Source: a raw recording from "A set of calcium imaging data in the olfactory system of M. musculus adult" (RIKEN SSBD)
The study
The authors use in vivo two-photon GCaMP imaging of sensory neuron cell bodies, their axon terminals in glomeruli, and mitral/tufted cells, comparing activity during nasal airflow (natural breathing, artificial sniffing or continuous flow) and during odors at several dilutions.

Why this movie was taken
It is one odor trial of many, in a living, tracheotomized mouse. GCaMP3 (brighter when calcium rises) is in mitral/tufted cells, probably dendrites in glomeruli (inferred). Odor: butyric acid 1:100 (inferred from file label) for 12 s, under artificial sniffing, one cycle per 0.6 s (inferred). Stimulus times were not recorded; onset is put at about 55 s, inferred from sampled trials of the series, so offset would be near 67 s. Both panels show the same 334 x 24 µm strip, 0.66 µm per pixel. Top: fluorescence, fixed contrast, lightly smoothed. Bottom: blurred dF/F against the 48-53 s mean; black no change, red to yellow to white increase, blue to cyan decrease. Frames are 0.099 s apart, each averaging 3 scans, covering 48.0-75.8 s of an 81 s recording. No motion or bleaching correction; detector offset not subtracted.

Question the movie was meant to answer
Does fluorescence in this strip change around the odor period, and if so where, when and in which direction?

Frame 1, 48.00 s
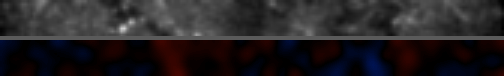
We are looking at the input layer of the olfactory bulb in a living mouse. Sensory neurons that share one odorant receptor send their axons into the same glomerulus, where they release glutamate onto the apical dendritic tufts of mitral and tufted cells. Local periglomerular and short-axon cells can suppress or reshape that drive, so a glomerulus may be excited or inhibited by an odor. GCaMP3 in the mitral/tufted cells reports calcium entering through glutamate receptors and voltage-gated channels, a slow proxy for depolarization and spiking. Tracheotomy separates breathing from nasal airflow, and artificial sniffing then draws air through the nose every 0.6 s or so. In other work, airflow alone can excite sensory neurons mechanically, so butyric acid will probably arrive on top of an already rhythmic input.

For now the network appears to be at its pre-odor baseline. Resting GCaMP3 fills broad, hazy territories, probably dendritic neuropil of several glomeruli, separated by dimmer gaps that may be vessels or glomerular borders; a few compact bright spots could be strongly labelled processes or somata. Weak increases and decreases lie side by side, with no territory strongly active. They could be sniff-driven or spontaneous activity, photon noise or slight brain movement, and one frame cannot separate these.

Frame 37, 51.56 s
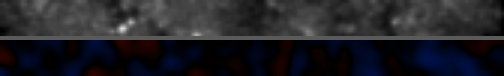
Before any odor, the mitral/tufted dendrites are already weakly following the artificial sniff. In the broad territory beyond the dark gap, GCaMP3 rises and falls about every 0.6 s, peaking near 48.1, 48.7, 49.3, 49.9, 50.5 and 51.1 s, with swings of only about 5% either side of baseline. The band just across the gap, the territory at the opposite end and the middle carry the same period more weakly. One cycle, due near 51.6 s, is nearly flat.

Airflow alone is the likely drive. In other work, sensory neurons respond to air pressure as well as odor and pass a breathing rhythm to the bulb (PMC8007577), so each artificial sniff probably releases a little glutamate even in clean air. Traces of ambient odor could contribute, and a very small depth movement with each sniff is hard to exclude, although the landmarks barely shift.

No territory holds a sustained change up or down. Fluorescence averaged over several sniffs stays level in the main territories, so bleaching is not evident here.

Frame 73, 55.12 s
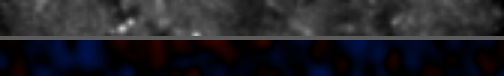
The mitral/tufted dendrites still show no odor response, even though the inferred onset, about 55 s, has just been reached. What continues is the weak sniff rhythm of the pre-odor state. The territory beyond the dark gap peaks near 52.3, 52.9 and 53.5 s, hardly rises near 54.0 s, then gives its largest pre-odor peak, about 12% above baseline, at 54.73 s. The opposite territory and the band across the gap rise and fall with it at lower amplitude.

The airflow-driven volleys therefore vary from sniff to sniff, perhaps because sniff strength or the spontaneous state of the network varies. The 54.73 s peak is a single brief cycle, back to baseline within about 0.3 s, so it is not the start of an odor response. No glomerular territory builds steadily in either direction, and the level averaged over several sniffs stays flat, which argues against bleaching.

This does not mean these glomeruli are insensitive to butyric acid. Odor must first be drawn in by a sniff, dissolve in mucus and trigger the sensory neurons' cAMP cascade before glutamate reaches these dendrites, and GCaMP3 then adds its own lag. The onset time is also only an estimate.

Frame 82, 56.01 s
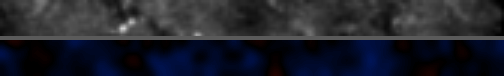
The mitral/tufted dendrites still show no odor response about 1 s after the inferred onset, but the territory beyond the dark gap goes on following the sniff. Its GCaMP3 signal rises about 5% at 55.32 s, dips at 55.62 s, rises again by 55.91 s and is falling at 56.01 s. These rises continue the spacing of the 54.73 s peak, one every 0.6 s, so they fit weak volleys driven by airflow better than noise.

The return to baseline within 0.1 s at 56.01 s is small enough to be the falling phase of such a volley plus photon noise. The slight decrease across most of the strip at that moment coincides with the low part of the cycle and probably does not report synaptic inhibition.

The narrow band just across the dark gap is about 8% low from 55.82 s. It also dipped this far before the odor period, at 48.2 s, so this is within its resting range and does not show inhibition by odor.

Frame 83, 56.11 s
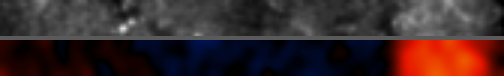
The mitral/tufted dendrites of one glomerulus have probably begun to respond to butyric acid. The territory beyond the dark gap was at baseline at 56.01 s, but one frame later its GCaMP3 signal is strongly raised along about 60 µm, a plausible glomerular width. Resting texture stays in place and brightens, while the rest of the strip stays near zero, so calcium entry explains this better than brain movement or a field-wide brightness change.

The whole territory rises together within about 0.1 s, with a sharp edge at the gap. That suggests a synchronous glutamate volley from sensory axons sharing one receptor, probably as a sniff draws in odor. In other work, glutamate spillover and gap junctions also help tufts within a glomerulus depolarize together.

Neighbouring territories show only weak, mixed changes, so neither recruitment nor lateral inhibition is evident there. Whether the response persists or follows each sniff cannot yet be judged.

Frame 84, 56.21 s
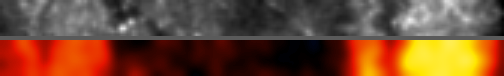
Butyric acid is now probably driving several glomeruli. In the first to respond, the mitral/tufted dendrites take up still more calcium, so its GCaMP3 rise has built over two successive frames rather than flickering away. The territory at the opposite end, near baseline one frame earlier, rises moderately along about 70 µm, and a band about 20 µm wide just across the dark gap rises too. That band could be the edge of another glomerulus or part of the first; the weaker rise in the gap itself may be blur.

The roughly 150 µm between them barely changes and its compact bright spots stay put, which argues against brain movement or activity spreading across the strip. Parallel input from sensory neurons with different receptors fits better. The delay of about 0.1 s could reflect lower receptor sensitivity or slower sensory recruitment, or simply a smaller signal that becomes detectable later. The quiet middle shows no clear inhibition.

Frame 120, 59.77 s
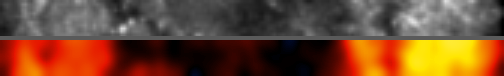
Butyric acid now drives a strong response in which every sniff delivers its own volley. The first two sniffs pile up on each other, and the mitral/tufted dendrites reach their highest calcium at about 56.9 s in the early territory and 57.0 s in the other two regions. After that GCaMP3 rises and falls every 0.6 s in all three regions without returning to baseline, so volleys ride on calcium left from earlier ones, partly because GCaMP3 itself is slow.

The early territory adapts most clearly in these seconds. Its peaks fall from about 140%, near the top of the measurable range, to about 100% by 59.3 s, and its troughs from about 115% to under 50%. The band across the gap declines in a similar way, whereas the opposite territory keeps peaks near 70-75% after its first overshoot. Sensory-neuron adaptation is a good candidate, since in other work habituated glomeruli still respond when their axons are stimulated directly (PMC4585128); GABAergic feedback or falling odor delivery could contribute.

The opposite territory and the band peak together, about 0.1 s after the early one, so the band is probably a separate glomerulus. At 59.77 s the early territory is already refilling while the others are at their trough. The middle rises about 10% and follows the sniff weakly, through weak input or out-of-focus light.

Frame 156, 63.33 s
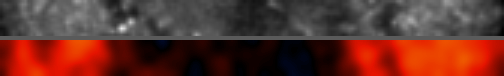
Butyric acid keeps driving one volley per sniff, and the three regions converge because they adapt at different rates. In the early territory, successive GCaMP3 peaks fall from about 93% near 59.9 s to about 72% near 62.9 s. The band across the gap loses more, from about 84% to 57%, and the opposite territory less, from about 71% to 62%. Troughs fall too, but the swing within each sniff remains large, so the dendrites still receive a distinct volley every 0.6 s.

The loss differs between regions while the middle stays only a few percent above baseline, so bleaching or a field-wide dimming fits poorly. Glomerulus-specific adaptation is more likely. In other work, glutamate input to these dendrites can itself adapt over successive sniffs, to a degree that differs between glomeruli and with odor concentration (PMC8059884), so the decline may already be present in the sensory input. Stronger GABAergic feedback or falling odor delivery remains possible.

The opposite territory and the band still peak about 0.1 s after the early one. At 63.33 s they are at their trough while the early territory has just begun to refill. Nothing in the middle amounts to lateral inhibition.

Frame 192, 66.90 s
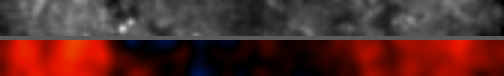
All three responding regions keep a steady sniff-by-sniff response to butyric acid, with only slow further adaptation. In the early territory the GCaMP3 peaks ease from about 68% to 59% and the troughs from about 28% to 20%. The opposite territory eases about as gently, from about 64% to 57% at its peaks, so the two now reach nearly the same height. The band across the gap continues to lose more, from about 58% to 42%, and is now the weakest.

Most of the adaptation is therefore over, and the sensory neurons probably still receive odor with each inhalation. Continued odor delivery at a roughly constant level, with desensitized sensory neurons or presynaptic GABAergic feedback setting a lower gain, fits this near steady state; GCaMP3 in the dendrites cannot separate those two.

The band shares the opposite territory's timing, about 0.1 s after the early territory, but adapts more like the early one. That mixture is easier to explain if it belongs to a separate glomerulus with its own receptor. The middle stays close to baseline without a consistent decrease, and no offset response has appeared. At 66.90 s the early territory and the band are both in a trough between volleys, which by itself does not signal the end of the odor.

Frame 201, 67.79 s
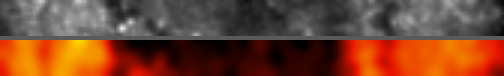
The mitral/tufted dendrites follow the artificial sniff, and the glomeruli do so in a fixed order. In the territory that responded first, GCaMP3 is low at 66.90 s, jumps by 67.00 s, peaks at 67.09 s, falls to a trough at 67.49 s and peaks again at 67.69 s, a 0.6 s cycle. The opposite territory runs about 0.1 s later: it is weakest at 67.00 and 67.59 s and peaks at 67.19 and 67.79 s. The small changes in the middle and the stable compact spots argue against movement.

Each inhalation probably triggers a fresh glutamate volley, with the delay set by receptor sensitivity or sensory recruitment. In other work, glutamate input to these dendrites starts at different latencies in different glomeruli, spread over roughly 0.1 s (PMC8059884), so the lag could arise before the bulb. It matches the staggered onset near 56.1-56.2 s. The band across the gap keeps the later timing, so it is probably a separate glomerulus.

Responses continue past the inferred 67 s offset at nearly unchanged strength, so odor probably lingers or the estimate is early.

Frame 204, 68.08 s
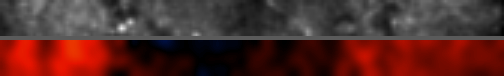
The mitral/tufted dendrites are in the falling phase of a sniff cycle, clearing calcium between volleys. The territory that responded first fades steadily over about 0.3 s, and by 68.08 s its GCaMP3 is only weakly above baseline. That is one 0.6 s cycle after its last trough, so this low point alone does not signal odor offset; the next inhalation should show whether drive returns.

The opposite territory barely dims by 67.89 s, then falls more clearly but stays higher. The band across the gap also holds until 67.89 s before fading, supporting its later timing and probable identity as a separate glomerulus.

With glutamate release probably pausing, calcium pumps and buffering lower dendritic calcium, and local GABAergic cells may shorten the response. The visible decay also includes slow calcium release from GCaMP3. Resting structures stay in place, so movement explains little. Slight decreases in the middle appear only in the last two frames and remain too small to call inhibition.

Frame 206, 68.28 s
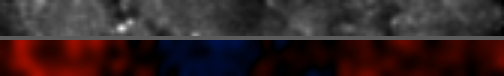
The odor drive to these glomeruli has probably just ended. A fresh volley was due in the early-responding territory at about 68.2 s, one 0.6 s cycle after its last jump, but its mitral/tufted dendrites keep dimming at 68.18 s and remain only faintly above baseline at 68.28 s. The opposite territory, which at this phase of the last cycle should be recovering, instead loses much of its GCaMP3 signal, and the band across the gap fades too. Compact spots stay in place, so movement is unlikely.

If sniffing continues, airflow alone now gives no comparable response. The response began near 56.1 s, so ending about 12 s later fits the odor duration with a similar lag at both ends, better than the long lingering I suggested. One missed volley could still be a late or weak sniff.

A weak decrease now spans about 60 µm of the middle. Post-odor inhibition is possible, but slow bleaching or loss of out-of-focus light could also unmask it.

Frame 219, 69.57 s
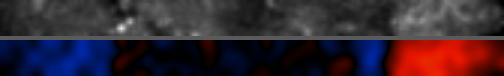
The glomeruli diverge after the presumed odor offset. The territory that responded first regains a rhythm, while the opposite territory and the band across the gap sink below their pre-odor level. The early responder misses one full volley and falls about 9% below baseline by 68.78 s. Its mitral/tufted dendrites then refill with calcium by 68.97 s, clear almost to baseline by 69.37 s and rise again, more strongly, by 69.57 s, one 0.6 s cycle later.

The returning volleys run roughly 0.1 s later than the odor-driven schedule, close to the weak pre-odor rhythm. That would suit airflow acting on sensory neurons that have become more responsive, or a low residual concentration of butyric acid, since weaker odor also tends to act later. Both exceed what airflow alone produced before odor.

The opposite territory dims progressively, its outer rim last, and the weak sniff rhythm it had before odor is no longer visible. Reduced sniff-driven input from adapted sensory neurons could do this, or GABAergic inhibition that outlasts the odor. In other work, glomeruli excited by an odor are often suppressed after it ends (PMC13066794). The middle falls less, so uniform bleaching fits poorly, and focus drift would not readily remove the rhythm.

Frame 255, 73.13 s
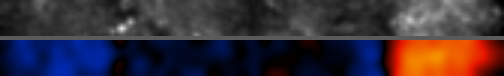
The mitral/tufted dendrites of the early responder grow more active well after the presumed odor offset, sniff by sniff. Their GCaMP3 signal peaks every 0.6 s, and the peaks climb from about 30% above baseline at 69.67 s to about 50% at 72.63 s. The swing within each sniff grows from about 22% to nearly 30% by 71.5 s and then holds, while the troughs climb from about 8% to 20%. Larger volleys and calcium left over between volleys therefore both contribute.

Simple washout of butyric acid should make drive decline. A falling concentration could still excite a sensitive receptor while its sensory neurons recover from desensitization or GABAergic inhibition of their terminals lifts. Airflow responses enhanced after odor are the alternative, because simple recovery should not exceed the weak pre-odor rhythm.

The opposite territory stays about 15% below baseline and has lost even the weak sniff rhythm it showed before odor. Airflow still drives its neighbour, so sniffing has not stopped; its own input has probably fallen, or inhibition holds it down. In other work, suppressed calcium in these dendrites usually goes with reduced glutamate input (PMC8059884), which favors the first. The band across the gap also stays low, with a faint ripple that may be light from the early responder. The middle stays near zero.

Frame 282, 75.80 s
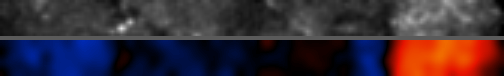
The early responder's mitral/tufted dendrites keep filling and clearing calcium every 0.6 s about 8 s after the presumed odor offset, but their climb has slowed. After a peak of about 55% at 73.23 s, one volley is weaker, about 45% at 73.82 s, and the next three recover to about 51%, 52% and 59% at 74.41, 75.01 and 75.60 s. The troughs between them hold at about 15-20% above baseline, and the signal at 75.80 s is again falling.

The rhythm is as regular as during odor, so the artificial sniff still paces it. Volley size varies from sniff to sniff, perhaps with sniff strength, and the last peak is the largest of the post-odor period, so a true plateau is not established. Because the lows stay above baseline, calcium probably does not clear fully between volleys. Persistent sniff-linked input fits, but residual odor and enhanced airflow responses remain inseparable.

The opposite territory stays about 15% below baseline without a detectable rhythm, and the band across the gap stays about 11% below with only a faint one. The same sniff therefore excites one glomerulus and no longer visibly drives another. Reduced input or lasting inhibition remains likelier than movement, because a change of focus would dim the opposite territory but not readily erase its sniff rhythm.

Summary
In the olfactory bulb, sensory axons carrying one odorant receptor converge on a glomerulus and excite mitral/tufted dendrites with glutamate; GCaMP3 reports the resulting calcium. From 48 to 56.01 s these dendrites showed only a weak 0.6 s rhythm, about 5% either side of baseline in the strongest territory, probably driven by airflow. At 56.11 s that territory, probably a glomerulus, rose as a unit. By 56.21 s a territory at the opposite end and a band across the dark gap had joined, while the middle rose only weakly. All three then followed every sniff throughout the odor, the later two peaking about 0.1 s after the first. Responses were largest at 56.9-57.0 s. The early responder and the band then adapted strongly, and the opposite territory much less. After the last volley, near 67.7 s, the early responder missed one sniff and the others faded. The early responder then resumed its rhythm and strengthened until about 73 s, with little further growth after that, while the opposite territory and the band stayed below baseline, through inhibition or reduced input.

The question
Yes, fluorescence changes around the odor period. The movie answers where, when and in which direction clearly, but ties the changes to butyric acid only partly. Before odor there is a weak sniff rhythm but no sustained response (48.00-56.01 s). Increases begin at 56.11 s in one end territory and at 56.21 s in the opposite territory and the band; all three are clearly raised even between volleys at 63.33 s and weak by 68.28 s. At 75.80 s the early responder is high again, while the other two are below baseline. The middle rises about 10% at first, then stays near baseline. The 12 s response matches the odor duration, and stable landmarks argue against large movement. Three other trials of the same odor in this strip show the same sequence, including the late increase and decreases, so chance focus drift is an unlikely cause. However, stimulus times are inferred, and none of these trials is an odor-free control.

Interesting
1. The early responder, after one missed sniff, becomes far more active than before odor and stays so to 75.80 s. Residual butyric acid at a sensitive receptor, or enhanced responses to airflow, could do this. The activity is clear and recurs in the other trials, the cause uncertain. Test: switch to clean continuous flow or stop sniffing after odor, measure odor at the nostril, and image axon terminals.

2. The opposite territory stays about 15% below baseline after odor and loses the weak sniff rhythm it had before. This could be GABAergic inhibition or loss of sniff-driven input from adapted sensory neurons. In other work, suppressed calcium in these dendrites nearly always came with reduced glutamate input (PMC8059884). Confidence in the decrease is fairly high, in its cause low. Test: repeat with a calcium-insensitive reference dye, add local GABA receptor blockers, and image the terminals.

3. Territories follow the sniff with a constant lag of about 0.1 s between them, possibly reflecting receptor sensitivity or sensory recruitment, and so a possible timing code. The early responder itself peaks about 0.1-0.2 s earlier in the cycle during odor than before or after it. Confidence in the lag is high, since it holds through the odor and in other trials; its cause is open. Test: record sniff pressure and vary concentration; a sensitivity-based lag should shrink at higher concentration.

